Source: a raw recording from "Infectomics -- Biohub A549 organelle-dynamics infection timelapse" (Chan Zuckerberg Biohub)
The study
The archive films live A549 human lung adenocarcinoma cells carrying fluorescent organelle reporters, uninfected or infected with Zika or dengue virus, on the Mantis label-free and light-sheet microscope. With this marker it holds 8 uninfected fields (wells B1, B3) and 8 dengue fields (B2, C2).

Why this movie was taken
It is one field of the dengue condition (MOI 5), well B2, not chosen for what it shows. Top panel: light-sheet fluorescence, green = G3BP1, a cytosolic protein that can gather in stress granules. A viral sensor (magenta) is listed, but this well shows only background there, so its cells appear to lack it; no channel reports which cells are infected. Bottom panel: label-free phase of the same field, one plane. 125 frames, 10 min apart, from 4.5 to 25.17 h after infection (taking the archive's 'hours post perturbation' as the first frame); virus was added before filming. 0.177 µm per pixel. Fluorescence is a projection that may not span the cells' whole depth, shown at fixed contrast with gamma 0.7; the brightest parts can saturate. Bleaching, drift and focus are uncorrected. Fields of one well may overlap.

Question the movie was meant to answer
None is stated for this field; it can be used to ask whether, when and in which cells G3BP1 level or distribution and cell shape change after dengue virus is added.

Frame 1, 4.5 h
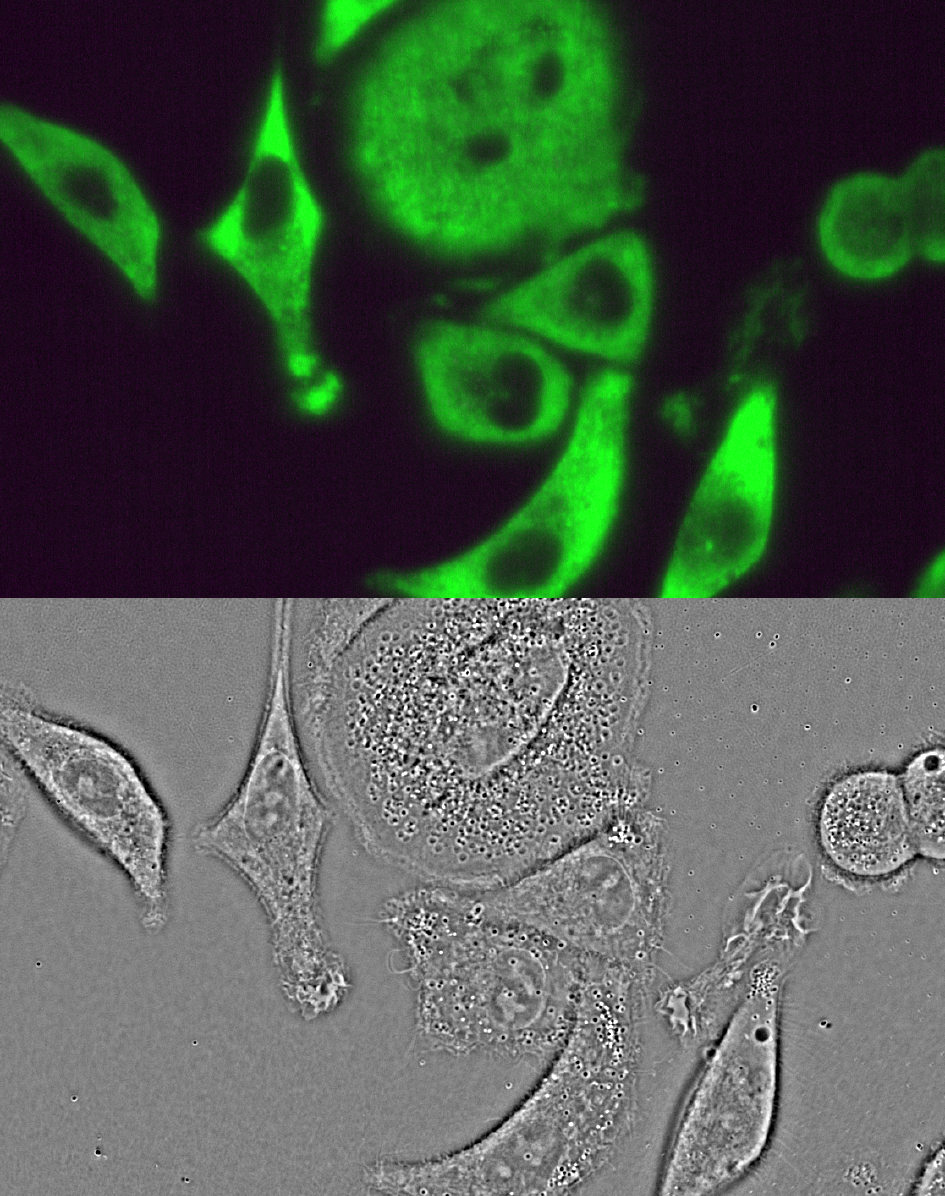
These are A549 lung epithelial cells, each reporting G3BP1, an RNA-binding protein that normally stays dispersed in the cytosol. When translation initiation stalls, for instance after PKR senses double-stranded RNA and eIF2α is phosphorylated, G3BP1 binds the released mRNA and condenses with it into stress granules. Dengue is a positive-strand RNA virus that translates and replicates on ER membranes. In other work it often blocks granule assembly, and its subgenomic RNA can bind G3BP1, so infection need not produce granules. The film can test whether G3BP1 is redistributed as infection proceeds, though nothing marks which cells are infected.

At 4.5 h, probably around entry and first viral translation, the cells look largely unstressed. G3BP1 fills the cytoplasm smoothly and is mostly excluded from nuclei; one small focus beside or over a nucleus in the bright spindle-shaped cell is too little to call a stress-granule response. Reporter level varies between cells, reflecting expression and cell thickness. Two elongated cells have ruffled, G3BP1-containing ends, suggesting active motility. A giant, vesicle-packed cell with a very large nucleus may be polyploid, and a rounded, touching pair may have just divided. With this little time since virus addition, these differences are probably ordinary culture heterogeneity.

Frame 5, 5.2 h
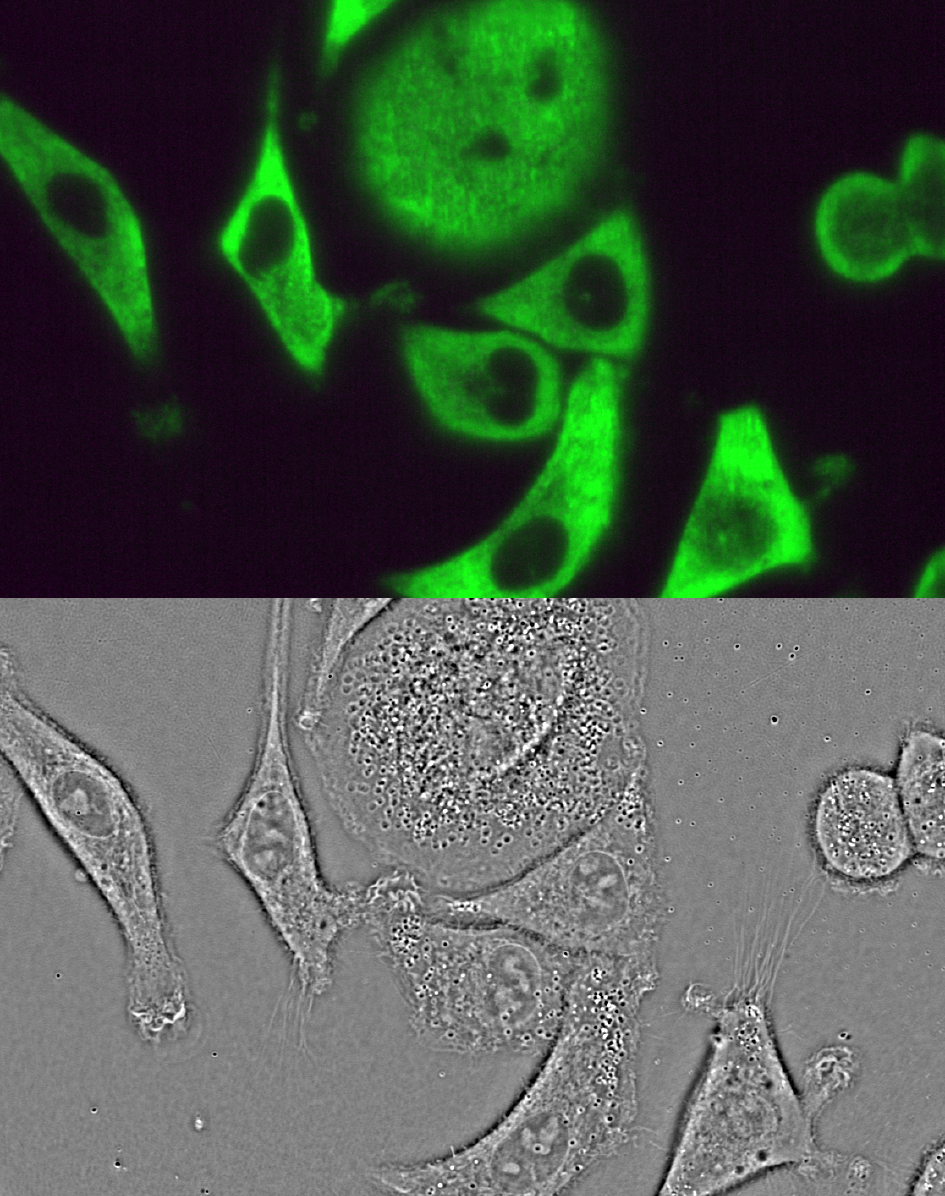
Three elongated cells are exploring and repolarising, while G3BP1 stays dispersed. The bright spindle cell pushes a ruffled process up to the rounded pair by 4.7–4.8 h. It then withdraws by 5.0 h, leaving thin retraction fibres still anchored to the substrate, as a new ruffle opens on its flank. Retraction after touch could be contact inhibition of locomotion, but the central spindle cell also abandons its long process with no neighbour at the tip, sending a side protrusion toward the central cluster instead. Probably Rac- and Arp2/3-driven actin builds each new front while RhoA-myosin contraction pulls in the old one. The leftmost cell simply extends one ruffled front.

G3BP1 is carried into these protrusions with the cytosol, so their patchy signal need not mean granules. The tiny perinuclear foci do not multiply, giving no sign of a stress-granule response. The rounded pair has not respread in 40 min, which slightly weakens the recent-division reading.

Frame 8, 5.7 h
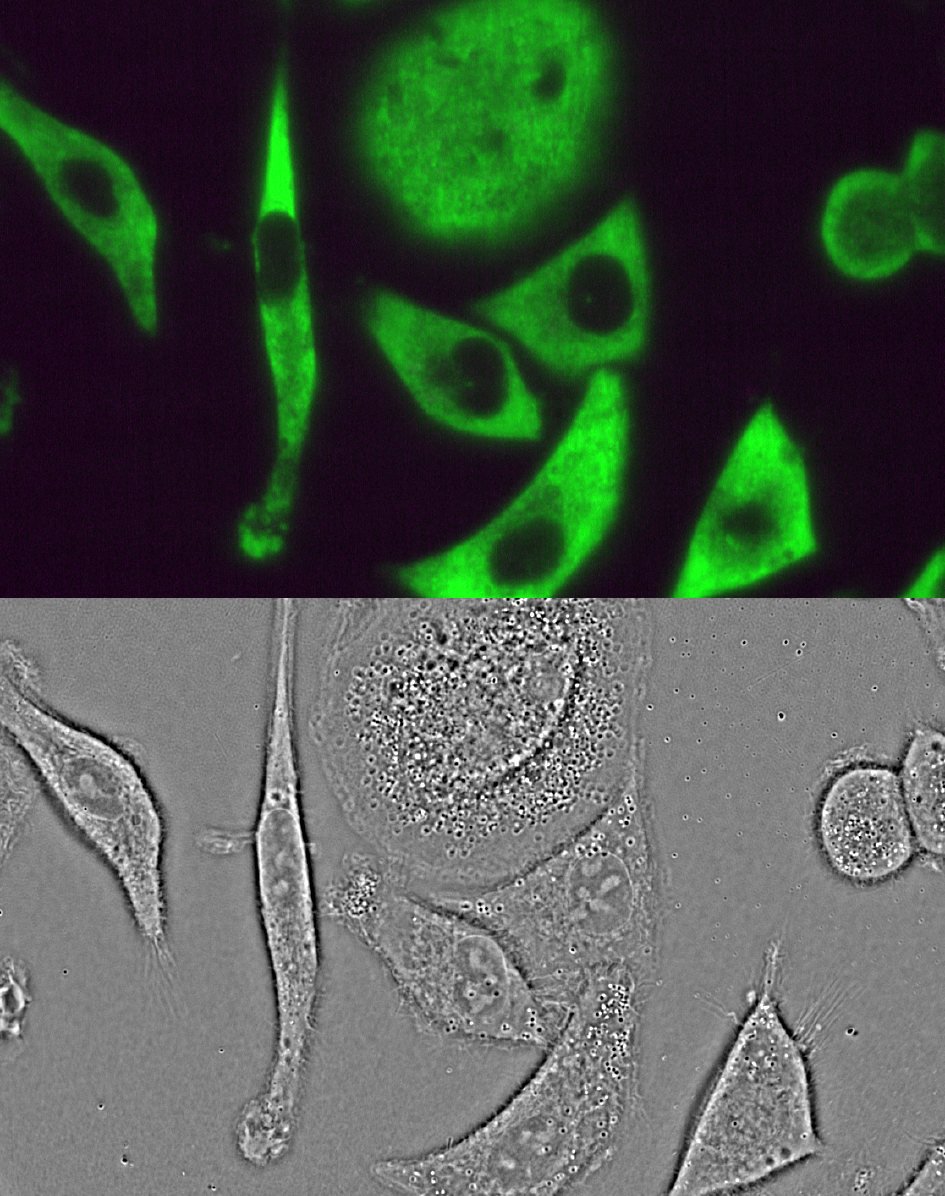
The elongated cells keep reversing polarity, building a front and dropping it within 10–20 min, while G3BP1 stays dispersed. The central spindle cell returns to the axis it had abandoned: by 5.3 h it opens a broad ruffle at that end, then stretches into a narrow spindle, drawing its nucleus out into a long oval. Tension along the actin-myosin cortex probably squeezes the nucleus. Its side protrusion is gone by then, while the ruffle it had met stays with the lower-left cluster cell, which elongates behind it. The two cells had therefore reached toward each other and parted, perhaps another contact-triggered retraction. The leftmost cell and the bright cell withdraw their fronts, leaving retraction fibres, and the leftmost now ruffles at its opposite end.

From 5.5 h, the spindle cell's knobbed tip holds G3BP1 clumps around dark, vacuole-like spaces. Folded ruffles, perhaps closing into macropinosomes, explain this better than stress granules, because the clumps are confined to the tip. The rounded pair still has not spread.

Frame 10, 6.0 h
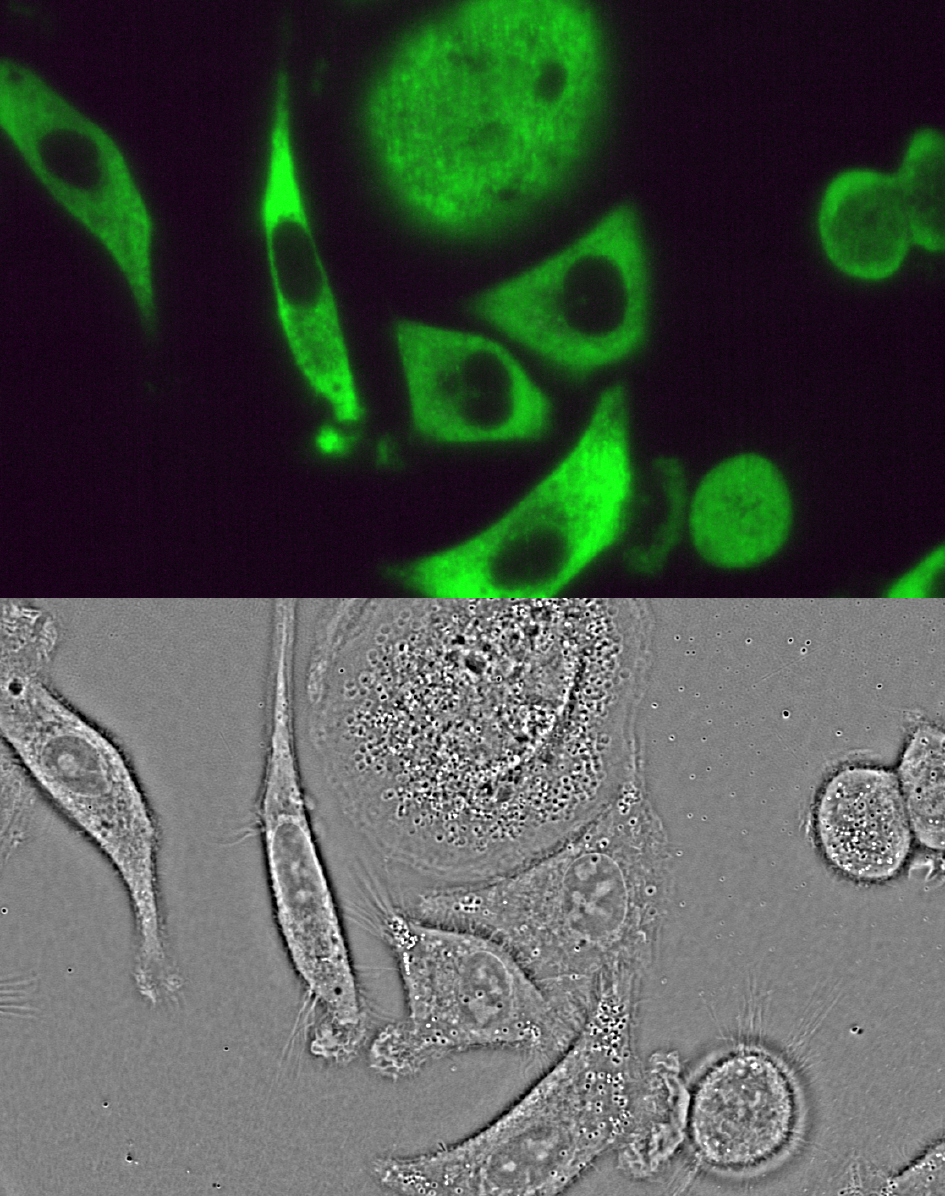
The bright cell that withdrew its fronts earlier is probably entering mitosis. Between 5.7 and 5.8 h it pulls its triangular body into an ovoid, and by 6.0 h it is a sphere tethered by radiating retraction fibres. Its nuclear shadow, already small and blurred at 5.7 h, is gone by 5.8 h, and G3BP1 fills the cell evenly, as expected once the nuclear envelope breaks down. In dividing cells, adhesions disassemble and RhoA-myosin tension rounds the cortex. Toxic rounding is less likely, as the outline is smooth and unblebbed, though chromosomes are not resolved. Its earlier retraction may therefore have been partly pre-mitotic.

The curved neighbour sends a ruffle toward it, a small bud at 5.8 h that is broad by 6.0 h. The central spindle cell opens a side ruffle at 5.8 h while its knobbed tip shrinks to a thin point, then drops the side ruffle and carries a fresh G3BP1-filled knob at the same end by 6.0 h. Clumps that come and go with the ruffle favour folded membrane over granules. The lower-left cluster cell swaps its old front for a new one. G3BP1 elsewhere stays dispersed.

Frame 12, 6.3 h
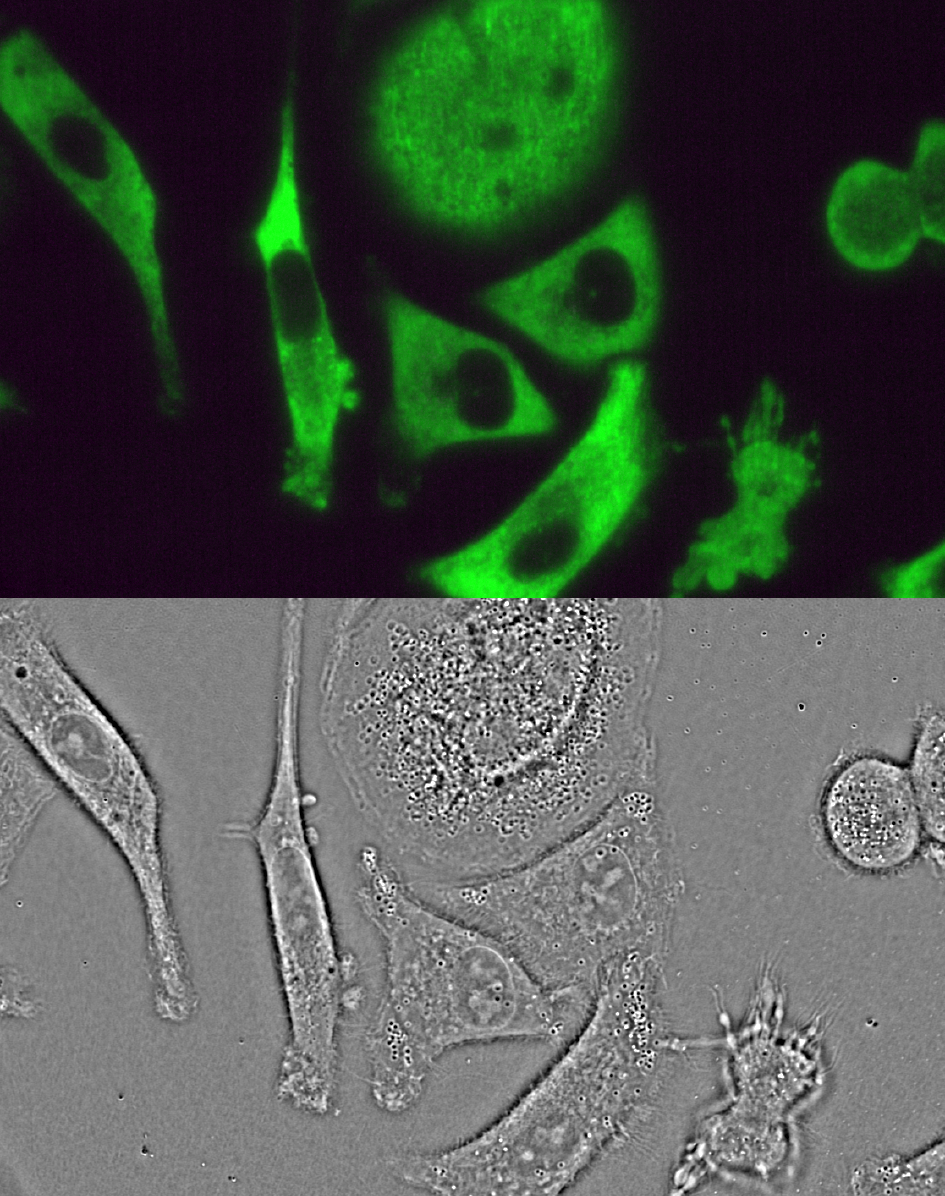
The rounded cell is now probably in cytokinesis, supporting the mitosis reading. It stays a smooth sphere through 6.2 h, then by 6.3 h has become two lobes joined by a waist, with G3BP1-filled knobs and finger-like protrusions around its outer ends. In dividing cells a RhoA-driven actomyosin ring pinches the equator while polar cortex blebs and daughters begin respreading, often along retraction fibres. About half an hour from rounding to furrow is quick but plausible. Apoptotic blebbing remains possible until two daughters flatten.

The curved neighbour withdraws its ruffle between 6.2 and 6.3 h, leaving a thin strand reaching the dividing cell, probably a membrane tether or retraction fibre.

The central spindle cell broadens the ruffle at its knobbed end by 6.2 h and adds flank blebs or small ruffles by 6.3 h. Its few tiny foci are not a convincing stress-granule response, and G3BP1 elsewhere stays dispersed.

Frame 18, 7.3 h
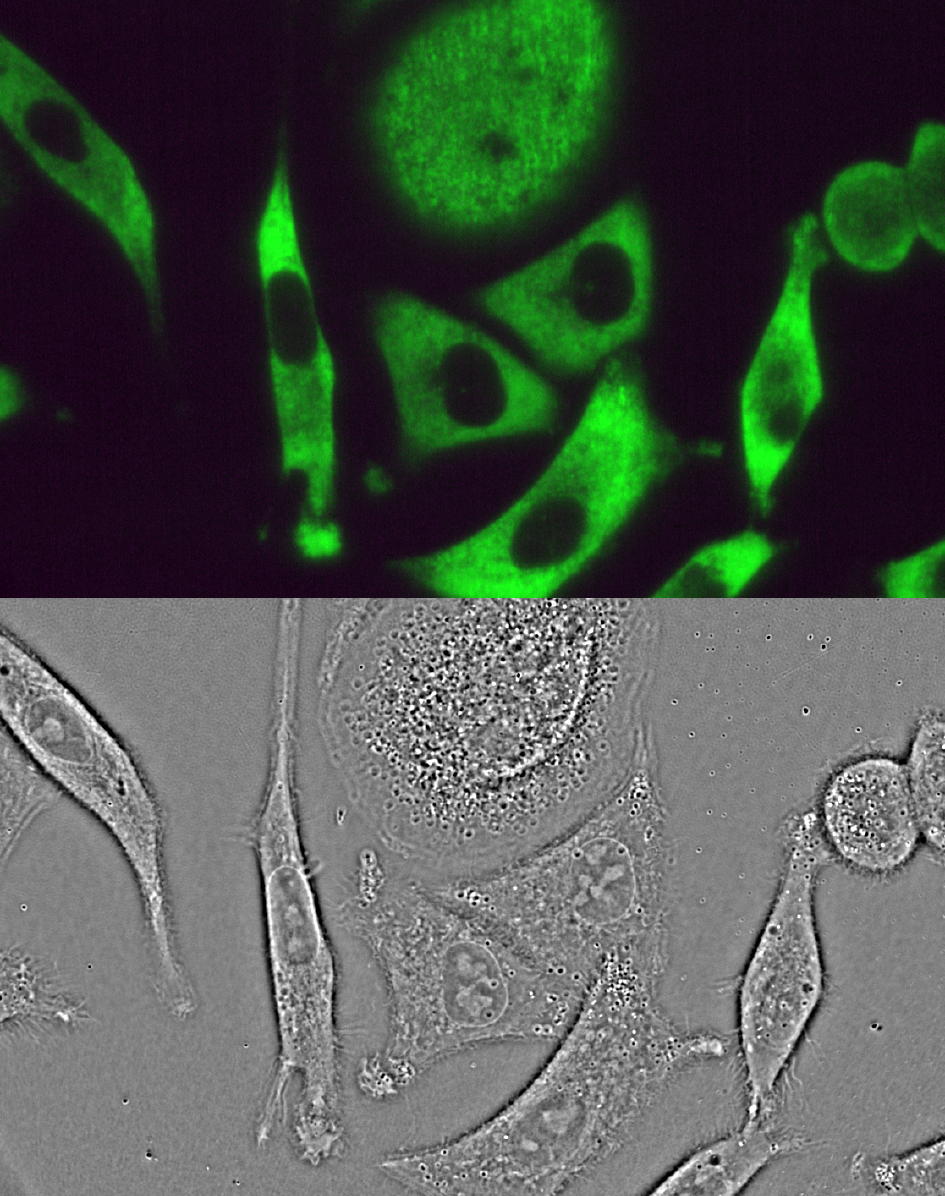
The divided cell has completed furrowing and its two daughters are rebuilding interphase shape, settling the mitosis reading and ruling out apoptotic blebbing. By 6.5 h they are smooth, separate bodies joined by a thin strand, probably the midbody bridge. A faint nuclear shadow returns and is clear by 6.8–7.0 h, as expected when the re-formed envelope excludes G3BP1. The upper daughter sprouts several ruffled knobs at 6.5–6.7 h, then one becomes its leading process. It elongates into a spindle by 7.2 h and reaches the rounded pair by 7.3 h. Its sister spreads the other way, though thin strands still lie between them, so abscission is uncertain. Renewed adhesion and Rac-driven actin probably power this migration.

The curved neighbour's strand loses the daughter around 7.0–7.2 h and becomes a short, ruffle-tipped process. The central spindle cell still alternates between side and end ruffles.

G3BP1 remains dispersed in every cell, so no stress-granule response is visible; whether the daughters are infected is unknown.

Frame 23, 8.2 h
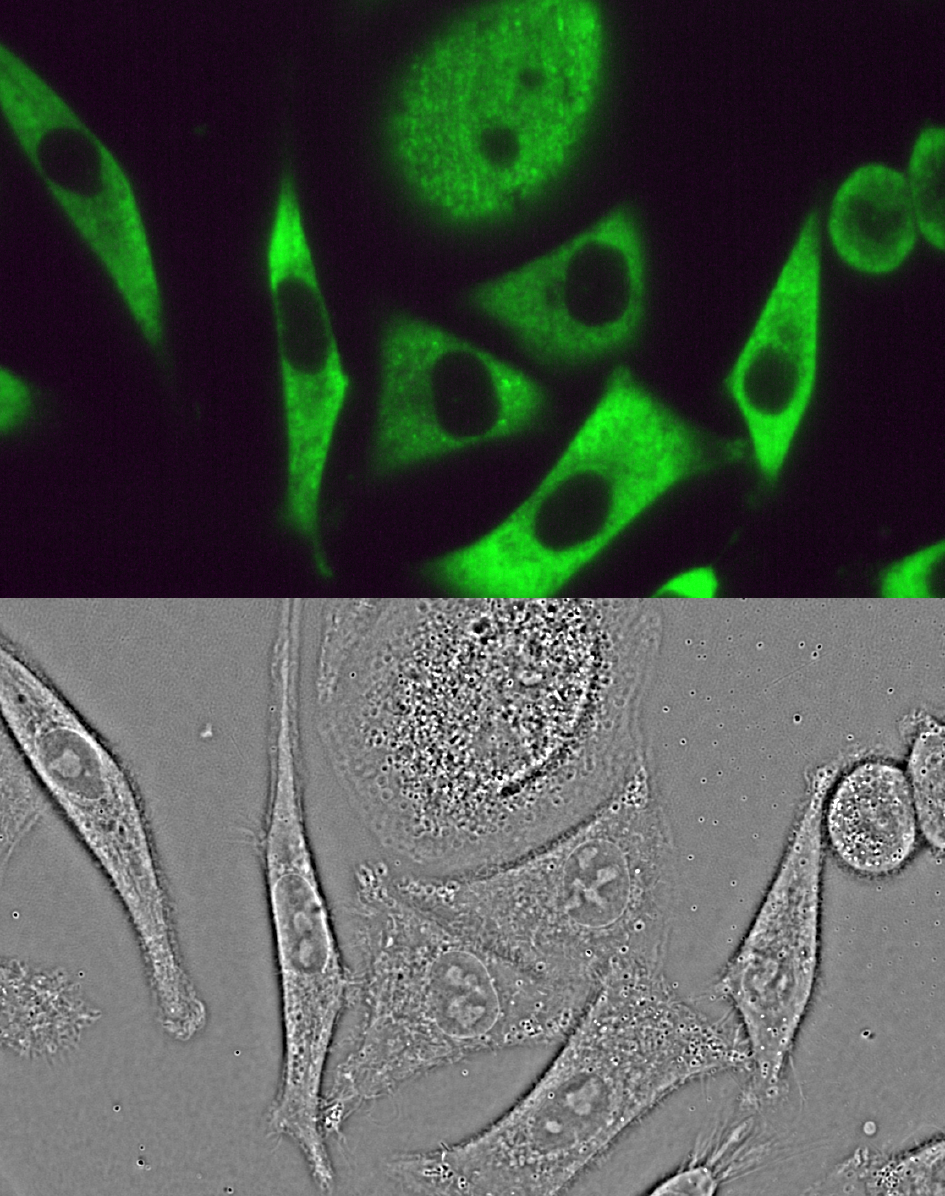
The left triangular cell of the central cluster is beginning to condense G3BP1 into small cytoplasmic foci, the first convincing candidate for a stress-granule response in this field. Its cytosol is smooth through 7.8 h, finely speckled at 8.0 h, and by 8.2 h holds brighter puncta beside the nucleus, mainly on the side toward its cluster neighbours. Those neighbours stay largely smooth, so a field-wide focus change is unlikely. Viral double-stranded RNA activating PKR, with stalled mRNAs then binding G3BP1, is one possible trigger. It would be early, however: in dengue-infected Huh7 cells, loss of host polysomes was reported at 18 h, the first time sampled, granules were not detected and eIF2α phosphorylation stayed basal (PMC5225315). Neither infection nor translation is reported here, so other stresses remain possible. Persistence and growth of the foci would strengthen the granule reading. The cell keeps its spread shape and intact nucleus.

The curved neighbour regrows its process and meets the upper daughter by 7.7 h, then broadens the contact. The daughter enlarges its nuclear shadow, consistent with nuclear re-expansion after mitosis, while its sister moves away, leaving retraction fibres. The central spindle cell loses its knobbed ruffle and tapers.

